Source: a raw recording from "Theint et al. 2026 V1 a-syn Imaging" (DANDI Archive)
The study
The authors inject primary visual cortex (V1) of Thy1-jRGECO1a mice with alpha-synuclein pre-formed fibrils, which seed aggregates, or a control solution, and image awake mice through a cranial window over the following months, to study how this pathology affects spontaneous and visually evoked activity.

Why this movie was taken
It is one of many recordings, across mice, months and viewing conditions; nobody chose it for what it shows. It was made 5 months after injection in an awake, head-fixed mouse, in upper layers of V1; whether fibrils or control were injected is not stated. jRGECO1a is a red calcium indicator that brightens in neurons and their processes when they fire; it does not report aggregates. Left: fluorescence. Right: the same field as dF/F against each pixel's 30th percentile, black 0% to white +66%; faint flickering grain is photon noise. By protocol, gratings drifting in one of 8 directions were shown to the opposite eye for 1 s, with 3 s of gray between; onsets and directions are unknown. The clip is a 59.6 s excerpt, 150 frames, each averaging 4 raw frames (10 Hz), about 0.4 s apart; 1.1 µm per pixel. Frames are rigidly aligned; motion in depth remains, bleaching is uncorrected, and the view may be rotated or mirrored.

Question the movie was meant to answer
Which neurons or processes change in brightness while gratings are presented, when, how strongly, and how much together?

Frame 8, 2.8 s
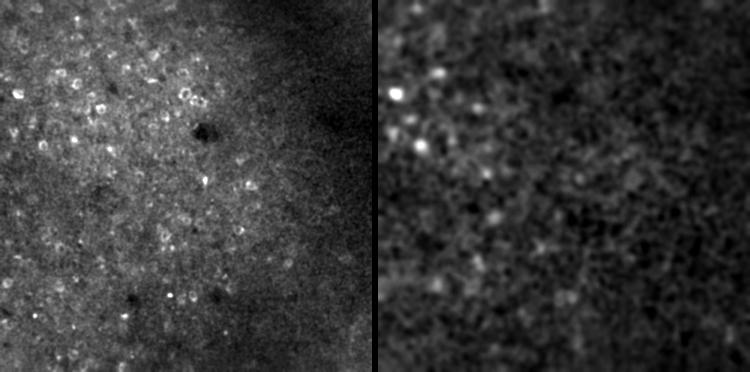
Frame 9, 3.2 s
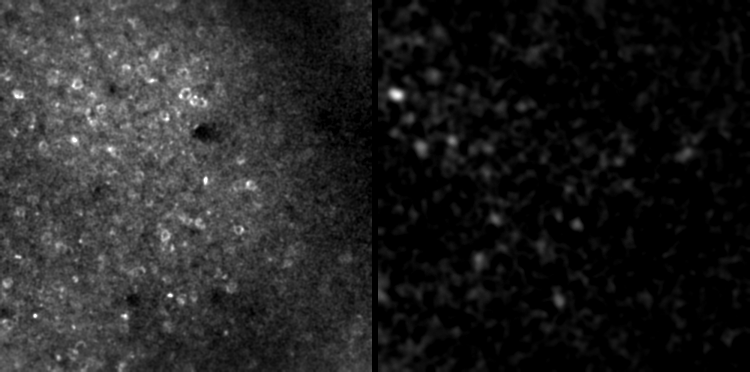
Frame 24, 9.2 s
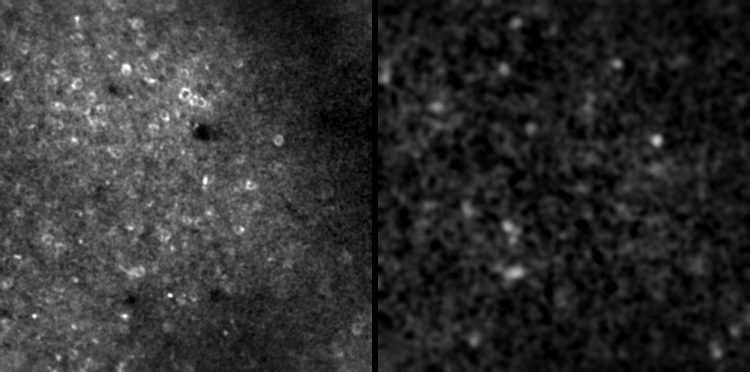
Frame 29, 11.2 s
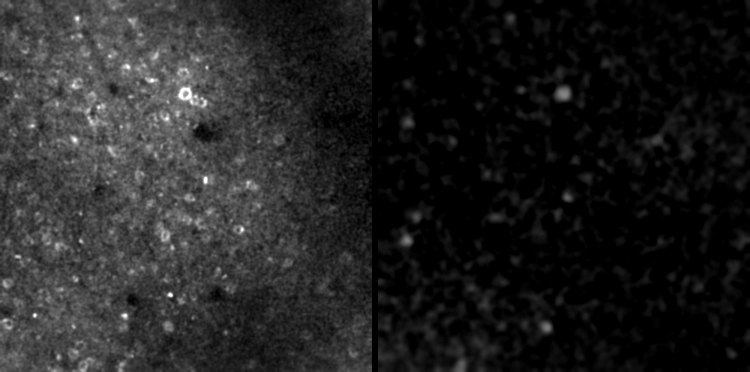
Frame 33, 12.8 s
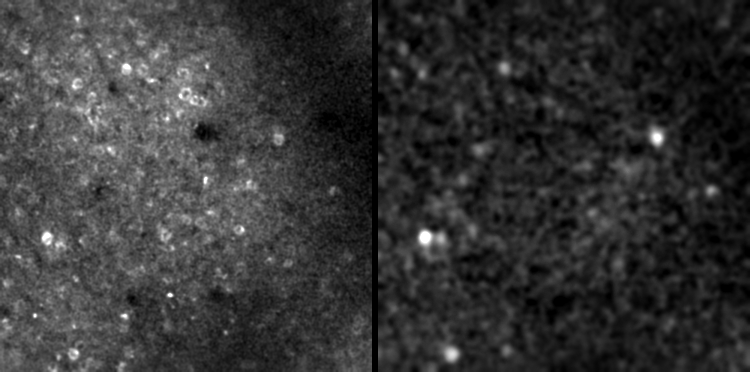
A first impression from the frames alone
Evoked groups replay after exactly 8 stimulus cycles (32 s), as if the 8 directions came in one fixed repeating order. The notes log each recurrence separately as 'a whole number of cycles', but together they line up at one lag. Numbering switch points from 0 at 2.8 s, the edge pair leads at cycles 0 and 3, then at 8 and 11 (2.8/34.8 s and 14.8/46.8 s). The lower-edge group appears at 1 and 4, then at 9 and 12 (6.8/38.8 s and 18.8/50.8 s). The far-edge and mid-field pair appears at 2, then 10 (10.8/42.8 s). The neighbour with the filled source is modest at 5 (22.8 s) and strong at 13 (54.8 s). All comparable cycles with a clear group match their partner 8 later. Inference: eight directions in a fixed sequence would do this and would let every cycle be assigned a sequence position without a stimulus log. It supports tuned visual responses much more strongly than 4 s locking alone. It also means sequence position and direction are confounded, so prediction or adaptation could shape responses. The pair at cycles 6/14 is weak, and the movie holds fewer than two full sequences.

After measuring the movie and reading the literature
Gratings came in one fixed repeating order
In this mouse's visual cortex about a third of the measured spots brighten again in the same order 32 seconds later, most likely because the eight moving-stripe stimuli were shown in one fixed, repeating order, so the pattern comes from the experiment plus ordinary visual tuning.

Two decisive tests could not be run: there is no stimulus log, and the recording beyond 59.6 s is not available. What can be tested supports the reader.

A subset of V1 sites that fire together on one grating trial fire together again eight trials, 32 s, later. Population similarity peaks at exactly 80 frames, and none of 500 surrogates reached it at any lag. Trial by trial, 6 of 7 pairs are positive, 5 of 7 trials pick the right partner, and exact permutation gives p=0.0004. The edge, lower-edge and vessel-gap somata correlate 0.93, 0.94 and 0.80 with themselves 32 s later. But only 36 of 120 sites repeat well, only 5 of the 15 most active do, and trials 6 and 14 do not match. This is tuned firing on top of other activity, not a full replay.

Whole-field brightness also carries 32 s structure, but regressing it out, or dropping the twenty best sites, leaves lag 80 first. Excerpting, four-frame averaging and alignment act on neighbouring frames only and cannot create a 32 s recurrence; the clip is one continuous stretch of raw frames, and partner frames carry different noise and different cells.

The recurrence is seen in 4 of 5 grating movies and 2 of 3 mice: all three of mouse 285 and, weakly, mouse 909. Mouse 627 shows nothing, with few active sites. The single spontaneous movie shows none despite 61 active sites.

The likely cause, inferred, is one fixed list of eight directions in each recording. Whether the list is the same across recordings is not shown. Trials three or five apart are the next most alike, and a step-of-three ring ranks first of 2,520 orders in two movies, third to fifth in mouse 909, and poorly at one month. That hints at 135-degree steps, though low similarity four trials apart in this movie speaks against it, and opposite directions placed three apart remain possible.

Consequences: where the effect is present, trials can be grouped by direction up to an unknown rotation without a log, and direction is confounded with list position. Separating expectation from tuning needs deliberate violations, as in the nearest paper I opened (PMC9981605). Nothing here requires expectation. The source paper could not be opened, and its Methods may state the order. As biology this is ordinary visual tuning, so it scores low.

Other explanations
1) Directions shuffled within each block, aligned by chance: below 2% for mouse 285 (exact p above). A log would settle it.
2) Intrinsic 32 s rhythm or spontaneous reactivation: about 1-2%; exact 8-trial multiple in two mice, absent in one spontaneous movie, which is from another mouse.
3) Movement, focus or arousal locked to 32 s: about 2-3% as main cause. Global brightness does repeat (0.43), but site identity repeats after regression and removal of the frame mean. No running or pupil record.
4) Repeated or spliced frames, or the averaging: excluded as far as the pixels allow; no near-identical consecutive frames, and partners 32 s apart carry different noise and different extra cells.
5) Fixed order plus learned prediction or adaptation: not excluded, nothing requires it; about 5%.
6) Opposite directions placed 3 trials apart instead of a 135-degree step: about 30%. Disjoint step-3 pairs are the best of 105 pairings in three movies, and low step-4 similarity in this movie favours it; but all 8 links being raised, and the vessel-gap cell's 4 and 7 beside the lower-edge cell's 1 and 4, favour the ring.

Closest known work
PMC9981605 (opened at passages) is the nearest: mouse V1 two-photon imaging with grating orientations random or rotating predictably. Same: predictable grating order, tuned V1 responses. Differs: 4 Hz without gaps, 30-degree steps, deliberate violations, so it can separate expectation from tuning. What is left as new here is only a fact about this dataset: its stimulus list can be recovered, up to rotation, from the activity.
PMC8643497 (opened at passages): alpha-synuclein seeding with cortical calcium imaging. Differs: striatal seeding; the grating and direction terms had no hit about visual stimulation.
PMC10849505 (opening only): multi-day sequence learning in V1 layer 2/3 with omissions. Differs: designed to test expectation.
PMC8397766 (opening only): V1 grating responses stable over weeks. Supports tuned responses being ordinary.

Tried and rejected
- Whole-field brightness as cause: it repeats at lag 80, but regression leaves the result.
- A few cells driving it: dropping the top 20 sites leaves lag 80 first in this movie and the 2-month movie, second at 1 month, eleventh in mouse 909.
- Choice of trial phase: all ten phases run; lag 8 is significant only around each movie's response phase, and never in the spontaneous movie.
- Same list start across sessions: the best cyclic shift was ambiguous, all shifts scoring alike.
- Same list in every session: the step-3 structure fails at 1 month, so not shown.
- Matching cells across mouse 285 sessions: fields looked different, not pursued.
- The 62.8 s against 30.8 s test: frames not available.

